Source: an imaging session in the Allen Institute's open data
# A chorus of inhibitory cells spans four visual areas and swells as a resting mouse's arousal ebbs

Parvalbumin (PV) cells are usually described as the local brakes of the cortex. They collect excitation from nearby pyramidal neurons and return fast inhibition to the same neighbourhood. Most of the 47 PV cells recorded in this mouse looked suitably local. Each watched its own part of the visual field and had its own preferences for motion.

Ten did something else. Although scattered over four visual areas, they rose and fell together, far more closely than they followed PV cells in their own small patch of tissue. They burst two or three times a minute while the mouse sat still. The largest bursts came when her pupil was small and ended as it widened. I call these cells the chorus. Their behaviour suggests that PV inhibition in upper visual cortex carries two signals: a local one about the scene, and a widely shared one about the animal's state.

## The cells and the experiment

Two main kinds of cortical neuron make parvalbumin. Basket cells, the large majority, inhibit the cell bodies of pyramidal neurons. Chandelier cells, some of which make parvalbumin, contact the start of the axon, where spikes begin. A genetic label for PV cells can include both.

The mouse was a 16-week-old female whose PV cells carried the calcium indicator GCaMP6s. Two depths, between 129 and 256 µm, were imaged in each of four areas at about 11 frames per second. Labelling was sparse. Leaving out fragments and cells seen twice, there were 8 cells in primary visual cortex (V1), 16 in the anterolateral area (AL), 12 in the rostrolateral area (RL) and 11 in the anteromedial area (AM). Activity is given as ΔF/F, the percentage change in fluorescence. It is a slow reflection of firing, so a "burst" here means a surge lasting seconds.

The head-fixed mouse had no task and was free to run, which she did 14% of the time. She saw small gratings that mapped receptive fields, a short series of large gratings, and two minutes each of grey and black screen. Then came 2,024 one-second presentations of bright moving dots on a dark screen. The dots filled a wide field, a small central patch, or both, with centre and surround moving in different directions. Either all, 60% or none of the dots moved together, a property called coherence. Results are for the resting mouse unless stated otherwise.

## Ten cells act together across areas

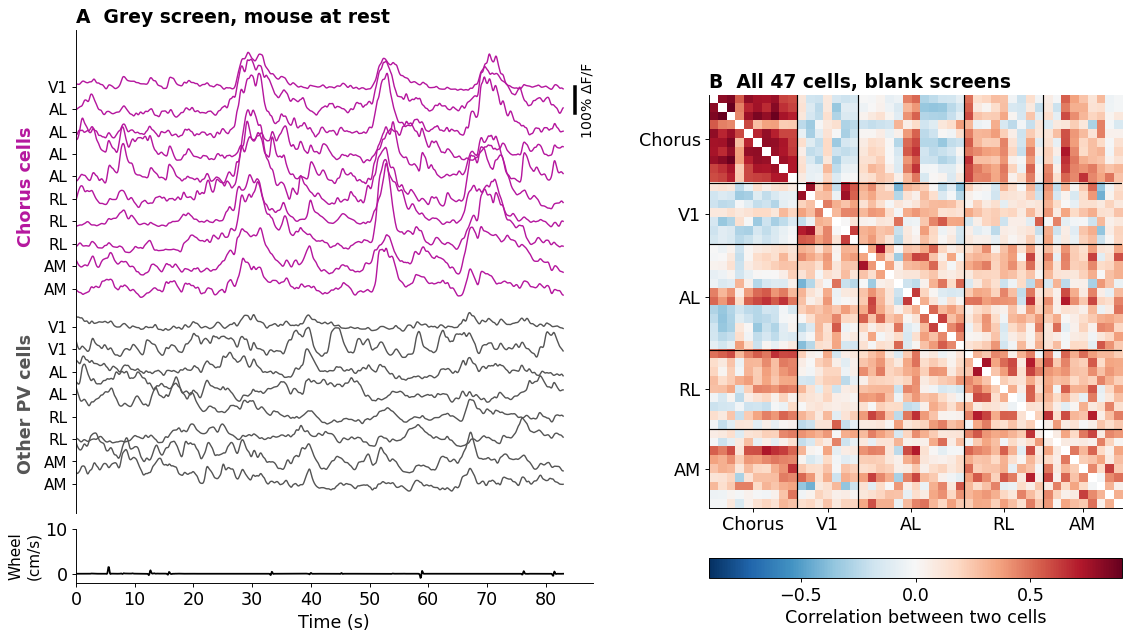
*A: the ten chorus cells and eight other PV cells in front of a grey screen. B: correlations between all cells on blank screens, with the other cells sorted by area.*

The chorus had one member in V1, four in AL, three in RL and two in AM. It first stood out through its shared trial-to-trial fluctuations during the dots, and it held together in the separate periods with nothing on the screen. There, two chorus cells in different areas had a median correlation of 0.70. Other PV cells reached 0.18 across areas and 0.26 within an area. A chorus cell and a non-member in the very same field of view reached only 0.15. None of 10,000 random sets of ten cells, drawn in the same numbers from each area, matched the chorus.

The coupling persisted on the black screen (0.62), during receptive-field mapping (0.60) and through every quarter of the 50 minutes of dots. Glow from surrounding tissue did not explain it: subtracting that glow in full left it at 0.70. Nor did it weaken when pupil, eye position, wheel movement and the average of the other cells were discounted. The group's edge was somewhat blurred, however. Three outsiders followed the chorus closely on blank screens, and one member followed it only loosely.

Ordinary PV cells were far more loosely coupled, even when they watched the same part of the scene. Pairs in different areas with receptive fields less than 20° apart were no more correlated on blank screens than pairs more than 60° apart. A modest advantage appeared only during the dots (0.29 against 0.18).

The likely mechanism is a widespread input to which particular PV cells are especially sensitive. Local connections could synchronise neighbours, but they would not easily bind cells in four areas while passing over the cells next door.

## The largest bursts fill the troughs of arousal

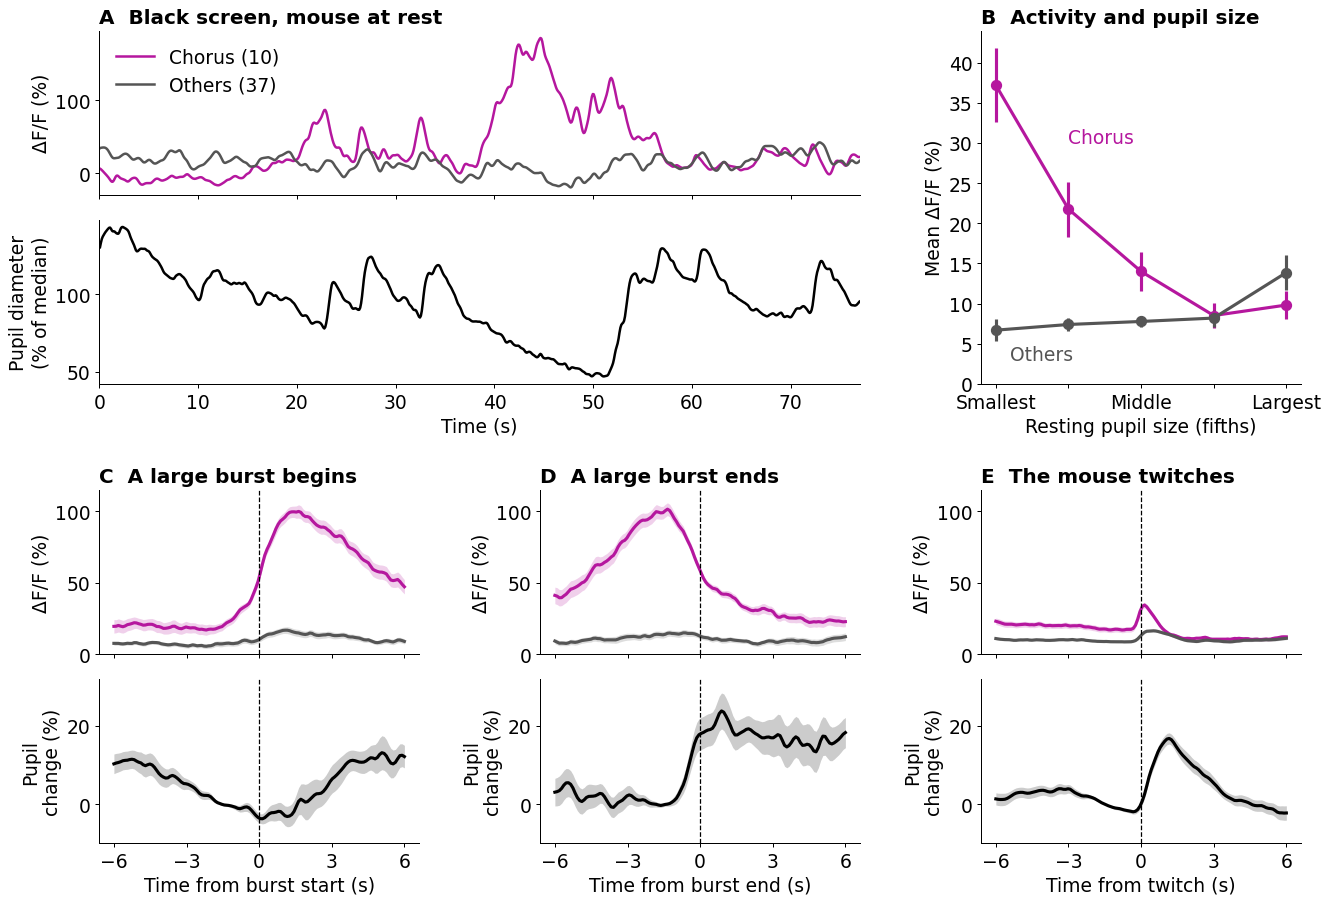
*A: an example with an unusually long burst. B: average activity by pupil size. C, D: 52 large bursts, aligned to their half-height on the way up and down. E: 227 twitches of the wheel.*

The chorus produced 117 bursts in 49 minutes of rest, or 2.4 per minute. The rate ranges from about one to four per minute depending on how large a surge must be to count. The average burst rose in under a second to about 50% ΔF/F, five times the chorus's response to dots, and took 2.3 seconds to fall by half. The four areas moved within 70 ms of one another, less than one imaging frame, so no leader could be established.

When the chorus burst in three areas, every member in the fourth rose too, by 29 to 58%. Many other PV cells rose a little, but their median was 5% and none exceeded 22%.

Bursts arose from low arousal, as judged by the pupil. Of 110 bursts outside the black-screen period, 69 began with the pupil in the smallest third of its resting range, where about 37 would be expected. The chorus averaged 37% ΔF/F in the smallest fifth of pupil sizes and 10% in the largest, and all ten members shared this decline. Its correlation with pupil size was −0.30, whereas the average of the ordinary cells leaned the other way (+0.26).

The pupil widened after about three quarters of bursts, but a small pupil tends to widen anyway, and did so at about 60% of comparable moments without a burst. The 52 large bursts, which passed 80% ΔF/F and lasted a median of 4.4 seconds, show the order of events. As they began, the pupil was typically still shrinking slightly (by 2%). As they ended, it widened in 43 of the 52, by a median of 22% overall. Only four began with a twitch of the wheel, which argues against a jolt of the brain under the microscope.

Stirring had a smaller effect. At twitches the pupil dilated, the chorus rose briefly by 17% ΔF/F and the other cells by 8%. Nine of the ten members then sank below their earlier level for several seconds. About a third of all bursts, mostly small ones, came with a twitch.

In other work, the visual cortex of an inactive mouse sometimes falls into a slow, synchronised rhythm (Bugeon and colleagues, 2022), and rapid dilations track brief activity in noradrenaline axons (Reimer and colleagues, 2016). Such a rhythm might drive the large bursts until a pulse of arousal ends it. This is a guess, since neither rhythm nor transmitter was measured.

## Running recruits nearly every cell, and arousal loosens the chorus

Running raised activity in 45 of the 47 cells and lowered it in none, with a median increase of 28% ΔF/F. That agrees with earlier findings for PV cells in V1 (Pakan and colleagues, 2016). The chorus was thus active at both extremes of arousal, but it had no special role here. Its increase was not reliably larger than that of the other cells, and both populations were halfway up at about the moment the wheel got going.

During the dots, the chorus's correlation across areas fell from 0.57 at rest to 0.34 in running, while that of the other cells stayed near 0.2. Running itself was not required. At rest, the correlation was 0.68 with the pupil in its smallest third and only 0.31 in its largest. The chorus's unity is thus mainly a feature of low arousal, probably because an alert animal supplies few of the large bursts that bind it.

## Chorus cells respond early and say little about position

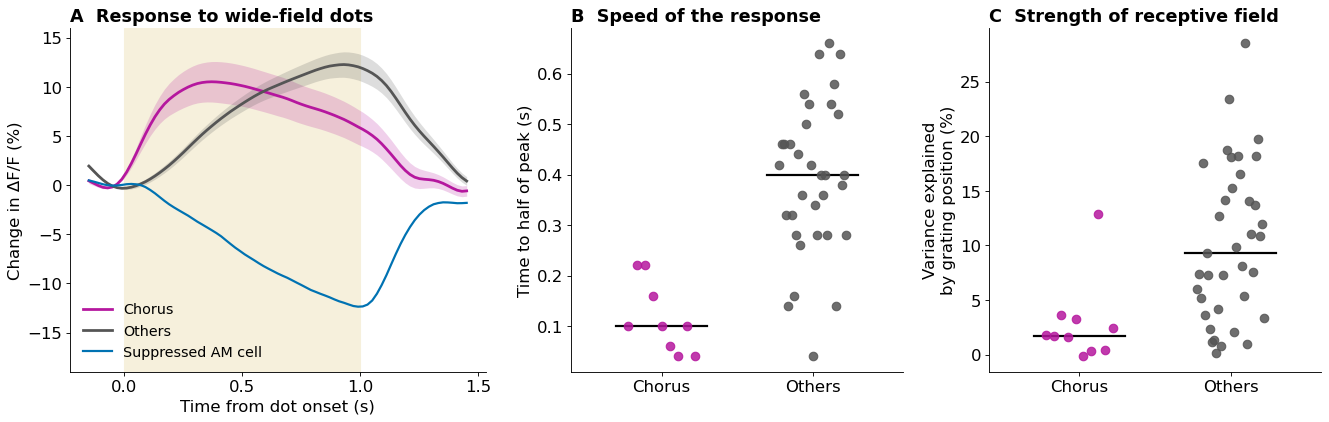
*A: responses to one second of wide-field dots (shaded). B: rise times of the cells with a measurable increase. C: how strongly each cell's response depended on where a small grating appeared. Black lines mark medians.*

The chorus was picked out by its fluctuations alone, yet its visual responses were also distinctive. When wide-field dots appeared, chorus cells reached half their peak in a median of 0.10 seconds, peaked at 0.36 seconds and declined while the dots were still moving. Other PV cells took 0.40 seconds to reach half their peak and kept climbing until 0.92 seconds. The gap outweighed the differences among areas, but in running it narrowed and became unreliable (0.23 against 0.32 seconds). Because calcium accumulates, the resting shapes probably reflect a brief volley in the chorus, perhaps to the sudden brightening, and sustained firing in the rest.

Of the 37 ordinary cells, 28 had a clear, single receptive field. Only 2 of the 10 chorus cells did. Grating position explained a median of 9.3% of response variance in ordinary cells and 1.7% in the chorus, although the two groups were similarly bright. Clear fields were about 22° wide in V1, 33 to 35° in RL and AL, and 51° in the four AM cells that had one.

The chorus was by no means blind. Seven members had some detectable preference for position. The ten together identified which of four directions the dots moved on 62% of held-out trials, better than random sets of ten other cells (47%, with chance at 25%). Eye movements also betrayed direction, and discounting them left 53% against 43%. Chorus cells may pool inputs from much of the visual field, or small gratings may simply drive them weakly.

Their cell type is unknown. Chandelier cells are one candidate: in V1 they are highly correlated with one another (Schneider-Mizell and colleagues, 2021), respond to images with little selectivity and lie near the top of layer 2/3 (Seignette and colleagues, 2024). The chorus made up 6 of 15 cells in the shallower planes and 4 of 32 in the deeper ones, a borderline difference. But identified chandelier cells are most active when the pupil is large, the reverse of the resting chorus. It is putative basket cells that are strongly active in the synchronised resting state (Bugeon and colleagues, 2022), so a subset of basket cells is at least as plausible.

## Coherent motion divides the population

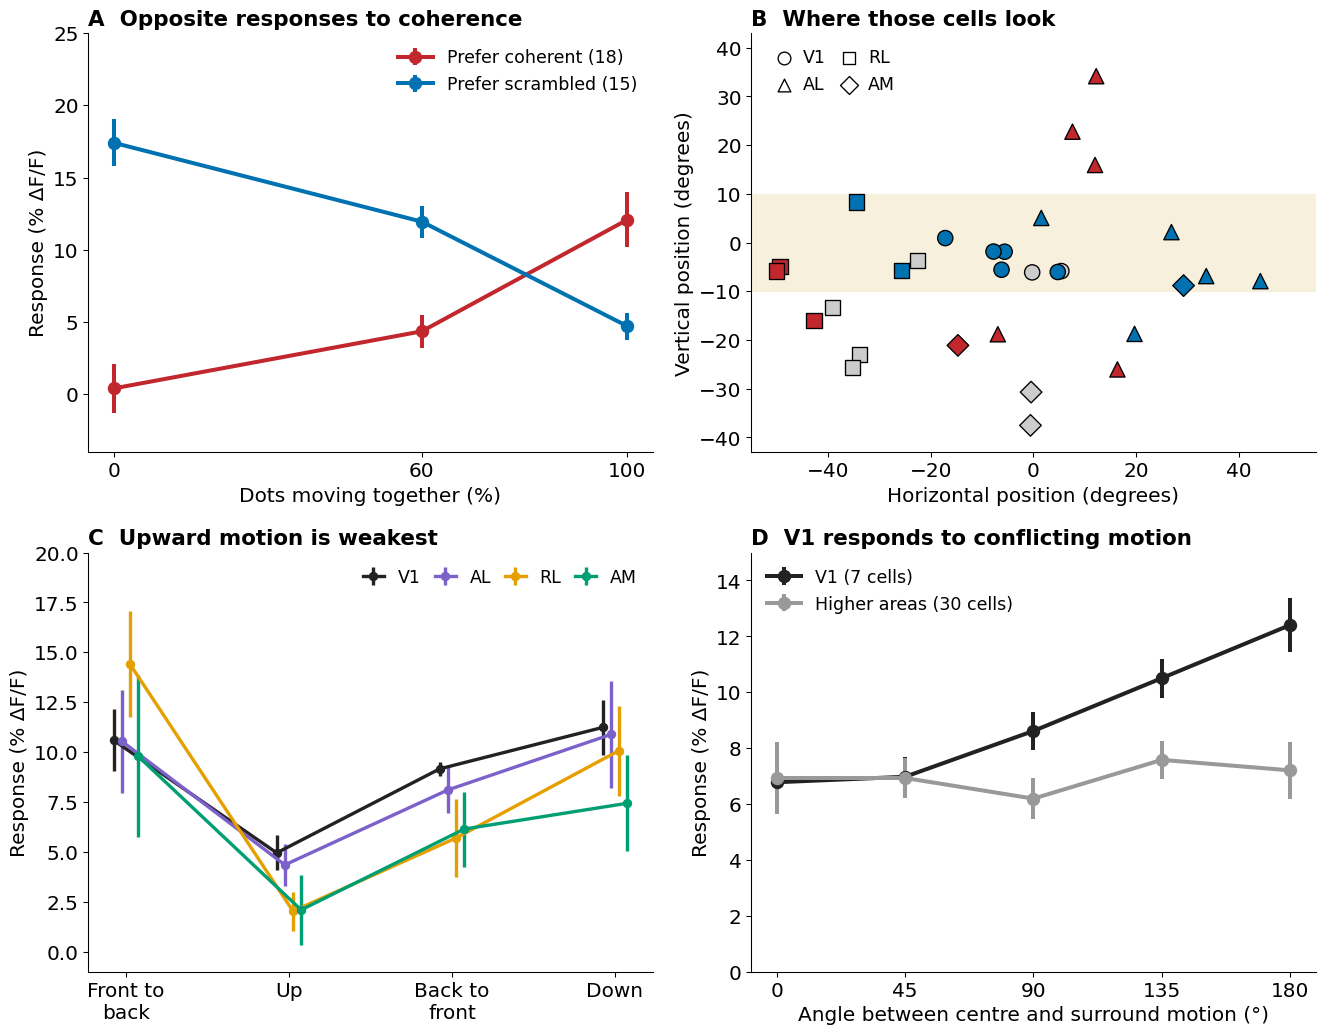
*A: two sets of cells, classified on centre-plus-surround trials and shown here on separate wide-field trials. B: receptive-field centres, coloured as in A, with grey for no preference. C: responses to fully coherent dots by direction. D: responses of non-chorus cells as centre and surround diverge.*

Raising coherence from 60% to 100% increased the response of 18 cells and reduced that of 15. All 33 kept the same sign on a separate set of trials comparing fully coherent with fully scrambled dots. Cells that preferred coherence gave responses of 0.4%, 4.4% and 12.1% ΔF/F as coherence went from none to 60% to full. The opposite set gave 17.4%, 11.9% and 4.7%. Most of these preferences survived running, and they held on trials with little eye movement. An average over all PV cells would have hidden two large, opposed effects.

V1 leaned entirely one way, with six of eight cells preferring the more scrambled motion and none the coherent. AM leaned the other way, six to one. AL and RL held both kinds.

Position in the visual field may also matter. Of 17 cells with receptive fields within 10° of the screen's horizontal midline, 12 preferred scrambled motion and 2 coherent. Of 13 looking higher or lower, 1 preferred scrambled and 7 coherent. I noticed this pattern after the fact, and it is entangled with area, since all the mapped V1 cells lay near the midline. Sit and Goard (2020) found stronger responses to coherent motion in the lower visual field. This small PV sample showed no such top-to-bottom gradient.

PV cells are strongly connected with pyramidal cells that share their selectivity (Znamenskiy and colleagues, 2024), so the split probably reflects different pools of excitatory input. Scrambled dots would stimulate inputs tuned to many directions at once, with little suppression from their surround. Coherent dots would favour a cell whose inputs sum matching motion across space.

## Upward is the weakest direction in every area

Nearly all cells distinguished among the four main directions of fully coherent wide-field motion, and they shared a bias. Front-to-back motion evoked an average of 11.4% ΔF/F, downward 9.9%, back-to-front 7.2% and upward just 3.3%. Twenty-two cells preferred front-to-back motion. None preferred upward, which was the worst direction for 29.

The eyes followed the dots, so eye movement is a serious rival explanation. However, the gap between front-to-back and upward motion remained after allowing for eye movement and pupil changes. It also persisted in running. The favourite direction was less fixed than the weakest: at 60% coherence, downward motion became the best for about half the cells.

A cell that pools many inputs tends to cancel their individual preferences and keep whatever bias they share. These PV cells may therefore reveal a bias in the surrounding excitatory population. Backward and downward flow is what the ground produces as a mouse moves forward, but that functional link is speculation.

## V1 cells respond more when centre and surround disagree

The seven ordinary V1 cells had receptive fields on or near the central patch. With fully coherent dots, their response grew from 6.8% ΔF/F for uniform motion to 12.4% when the centre moved against the surround. Uniform trials had no separate patch, but a patch differing by only 45° gave an equally small response. Six of the seven individually preferred large angles of disagreement to small ones. At 60% coherence the effect was small and unreliable (11.3% against 13.3%).

No cell in any area was reliably tuned to the direction of the central patch shown alone. What mattered in V1 was the relation between the two motions. Ordinary cells in the higher areas showed no average effect (6.9% against 7.2%). Most of these cells looked away from the patch, so this does not show that higher areas lack the computation.

The V1 preferences for conflict and for scrambled dots may have a single cause. Uniform motion probably suppresses the local excitatory network through its surround, and disagreement relieves that suppression. The PV cells would then be following the network's activity. They are unlikely to be the source of this suppression, because they were least active when it should be strongest. A simpler contribution is also possible: a receptive field that straddles the border receives two directions of motion at once.

## A few cells are suppressed

Wide-field dots excited 42 cells and suppressed two, both in AM. One fell only slightly. The other declined by 12% ΔF/F during the stimulus and recovered most of that within 0.4 seconds of its end. Six cells, four in AM and two in AL, were more active with the small patch alone than with the wide field. Surround suppression could explain this, but so could the darker screen on those trials.

Large gratings were unexpectedly poor stimuli. Across 59 resting trials, no cell ended the grating reliably above its starting level, and seven ended below it, four of them in V1. The gaps were only half a second long, so this may partly reflect responses to the previous grating's disappearance.

Two AL cells also dipped during chorus bursts, by 9% and 12%. Their decline began before the chorus rose, which argues against direct inhibition by the chorus. Both were more active when the pupil was large, so falling arousal more probably withdrew their excitation.

## What this session establishes

In one mouse on one day, about a fifth of the visible PV cells formed a group that crossed area boundaries, burst most strongly in the troughs of resting arousal and responded briskly to visual onsets. The rest were more local and more varied. Sparse labelling makes that fraction a poor estimate for PV cells in general, and pyramidal cells were not recorded, so the effect of a burst on the cortex remains unknown. The low-arousal interpretation makes a testable prediction: an electrode beside these cells should record a slow rhythm that starts and stops with each large burst.

